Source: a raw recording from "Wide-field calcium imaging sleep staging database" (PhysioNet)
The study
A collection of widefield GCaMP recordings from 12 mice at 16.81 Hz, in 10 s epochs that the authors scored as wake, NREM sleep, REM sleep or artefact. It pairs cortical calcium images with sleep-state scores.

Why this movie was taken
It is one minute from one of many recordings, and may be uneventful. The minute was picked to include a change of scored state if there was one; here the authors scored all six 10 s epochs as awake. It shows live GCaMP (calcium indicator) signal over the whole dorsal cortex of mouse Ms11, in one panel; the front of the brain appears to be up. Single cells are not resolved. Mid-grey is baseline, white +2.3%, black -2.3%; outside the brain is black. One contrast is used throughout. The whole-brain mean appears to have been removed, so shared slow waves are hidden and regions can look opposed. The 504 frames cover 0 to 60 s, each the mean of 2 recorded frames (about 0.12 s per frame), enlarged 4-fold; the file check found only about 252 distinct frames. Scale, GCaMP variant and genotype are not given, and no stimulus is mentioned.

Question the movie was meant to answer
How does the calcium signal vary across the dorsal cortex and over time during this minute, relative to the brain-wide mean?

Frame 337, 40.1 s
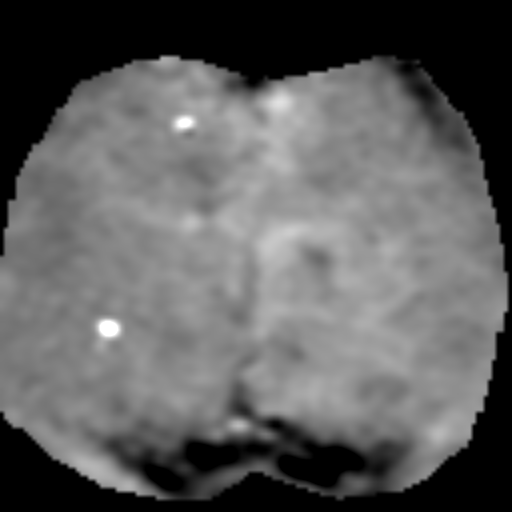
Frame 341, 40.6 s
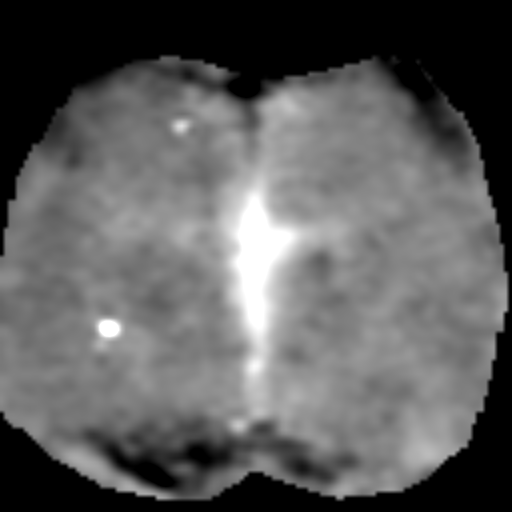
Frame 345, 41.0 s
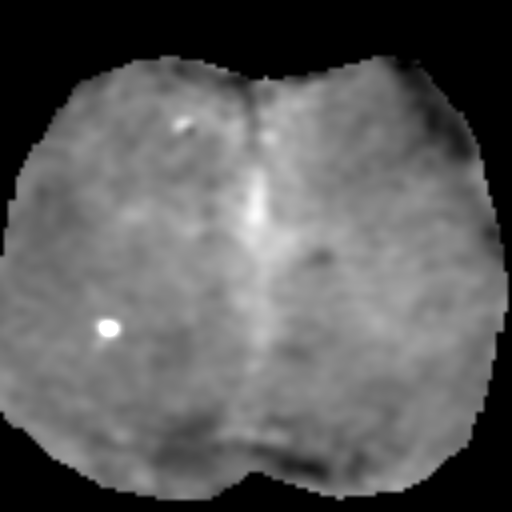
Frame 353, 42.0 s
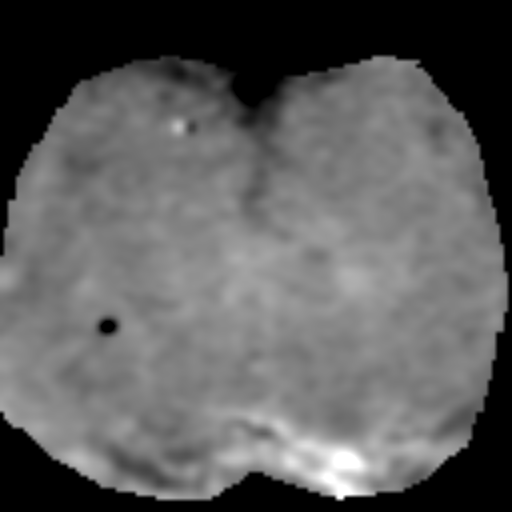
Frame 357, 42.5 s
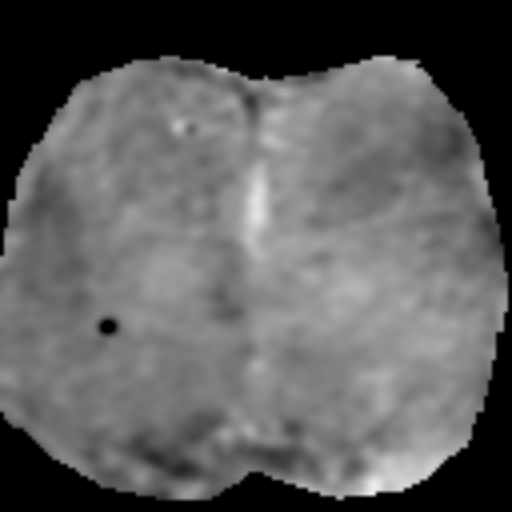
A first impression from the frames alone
Several unrelated structures change to a new resting state at about 40 to 42 s and do not return within the minute. Frames: the notes treat 40 s as a disturbance that settles, but several structures settle somewhere new. The midline is below baseline in nearly every view from 1.4 to 39.2 s, and neutral or above baseline in most views from 46 to 60 s. The kinked segment is a steady dark dash until 39.2 s and is largely absent from the quiet views after 46 s. The posterior spot goes from saturated high to saturated low and stays low to the end. The anterior spot becomes a small bright/dark pair and regrows only partly from 55.8 s. The anterolateral margin is mostly dark before and mostly neutral or bright after. Inference: brain, skull or illumination moved to a second stable position or pressure state, so 'baseline' differs before and after, and slow regional differences across 40 s should not be read as activity. A lasting change in dural vessel tone or posture is a more biological alternative.

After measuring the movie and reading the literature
Changes cluster near 40 s, no single switch
Around a burst of probable movement at 40 s in one awake mouse, five image features differ before and after, but they do not switch together, the midline first returns to its old level, and two of the features are spots that also flip by themselves in other recordings.

The decisive tests, registration of raw frames, vessel width, reflectance and a movement record, cannot be run on this excerpt, so causes below are inferred. This is one event in one movie.

The first reader is right that the image differs before and after 40 s. The midline, probably the superior sagittal sinus, averages -0.56% before and +0.45% after, and its kinked segment -0.32% and +0.14%; flanking control strips shift at most 0.17%. With coarse windows, five of five regions shift around 41.1-41.3 s, against at most three or four in the other movies of this mouse. That clustering counts for the reader.

The claim of one new resting state is weaker. The largest disturbance of the minute starts at 40.0 s, with displacement-like texture at the back edge for about 3 s. The midline and kink step then, but the anterior spot at 40.5, the posterior spot at 41.2 and the right margin at 41.9 s. Midline and kink, which correlate at 0.93 and are one witness, return into their earlier range by 43-44 s; the midline then ramps at 0.108% per second. The anterior spot had been eroding since about 20 s, and the margin oscillates throughout.

Other movies of the mouse help to separate causes. The spots keep the same positions in four of four movies, and at least one jumps abruptly in each of the other three. Three of four posterior-spot jumps have no extreme change in the rest of the brain nearby; this one falls inside the burst. Some anterior jumps also fall in bursts, so movement may trigger some flips. An optical or processing defect is likely, of unknown kind. The midline wanders in either direction in three of three other movies, and in fc4 it goes bright, dark and bright again. Yet only 8 of 22 bursts brighten it and 7 of 22 darken it, so no fixed movement response is shown.

I favour a movement burst, a slow midline absorption or venous change and unstable spots, overlapping in time (about 70%). A lasting small displacement as common trigger remains possible (about 20%). A splice at the epoch boundary is unlikely, since spots and margin cross it continuously. A one-minute excerpt can make slow wander look permanent.

The nearest opened paper reports locomotion-linked change in large veins near the sagittal sinus. Nothing is established as new. The record is silent, and the source paper was not found. The practical warning stands: slow differences across 40 s at midline, margin and spots should not be read as neural activity.

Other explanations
A. Lasting small shift of brain, skull or optics (about 20% as the common trigger, including of the spots). For: 5 of 5 regions at 41.1-41.3 s, bright/dark pair at the anterior spot, off-midline before/after map. Against: staggered steps, midline/kink return and ramp, margin oscillation, spot flips outside bursts. Raw-frame registration, the decisive test, cannot be run.
B. Two-state change of venous or dural tone (about 6%). For: midline location; known movement-linked venous changes. Against: return and ramp rather than plateau; it does not explain the spots.
C. Splice or epoch-joining fault (about 3%). For: onset within one displayed frame of the 40-s epoch boundary; one other boundary (fc6, 20 s) is also high, at the 98th percentile, but coincides with a burst. Against: disturbance lasts 3 s, spots and margin cross the boundary continuously, and the other four boundaries of this movie are ordinary (percentiles 0.22-0.78).
D. Midline neural activity (about 1%). For: none specific. Against: narrow vessel-shaped pattern with edge movement.
E. Processing. Global-mean removal can offset all regions but not make a narrow midline change when neighbouring strips move at most 0.17. Detrending over the full recording could add slow slope but not the 40-s onset. Averaging two frames can only blur the spot flip by one frame. Taking one minute out of a longer recording can make a slow wander look like a permanent change; this is likely for 'do not return'.

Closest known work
NEAREST: PMC11931294 (opened at passages): in awake mice, locomotion gives an early fall in total haemoglobin in large veins draining to the sagittal sinus and in meningeal veins. Same: midline venous site, seconds timescale, probable movement. Different: haemoglobin imaged, locomotion recorded, no two-state switch.
PMC12119086 (opened at passages): vessel occlusion changes apparent GFP fluorescence at locomotion onset; the sagittal sinus is suspected to contribute strongly near the midline, and brain movement is discussed. Different: GFP, local windows, behaviour measured.
PMC4181491 (opened, short abstract): most dural vessels constrict in locomotion (-11.2±5.7%).
PMC9976616 and PMC5648115, opened at passages: processing only.
Left as new: nothing established; at most one example of a midline ramp after a burst, of untested cause.

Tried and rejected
Duplicates: no identical consecutive frames. Exactly simultaneous step: rejected by step times, though coarse-window clustering is confirmed, which went against my first reading. Epoch splice: five boundaries in each of six movies. Burst-locked midline brightening as a rule: failed, 8 of 22 Ms11 bursts (main 3/7, fc4 3/7, fc10 1/2, fc6 1/6); darkening 7 of 22; other mice, unmatched anatomy, 2 of 9 brighten. Common whole-field mode: the main before/after map correlates with midline-linked maps of other Ms11 movies at 0.63, 0.54, 0.22 over all pixels but 0.30, 0.41, -0.34 off the midline, not established. Other mice as a midline control: the most variable column is 56 there, not 62-63, so they are weak controls and no absence is claimed from them. Not possible: raw registration, vessel width, reflectance, following minutes.

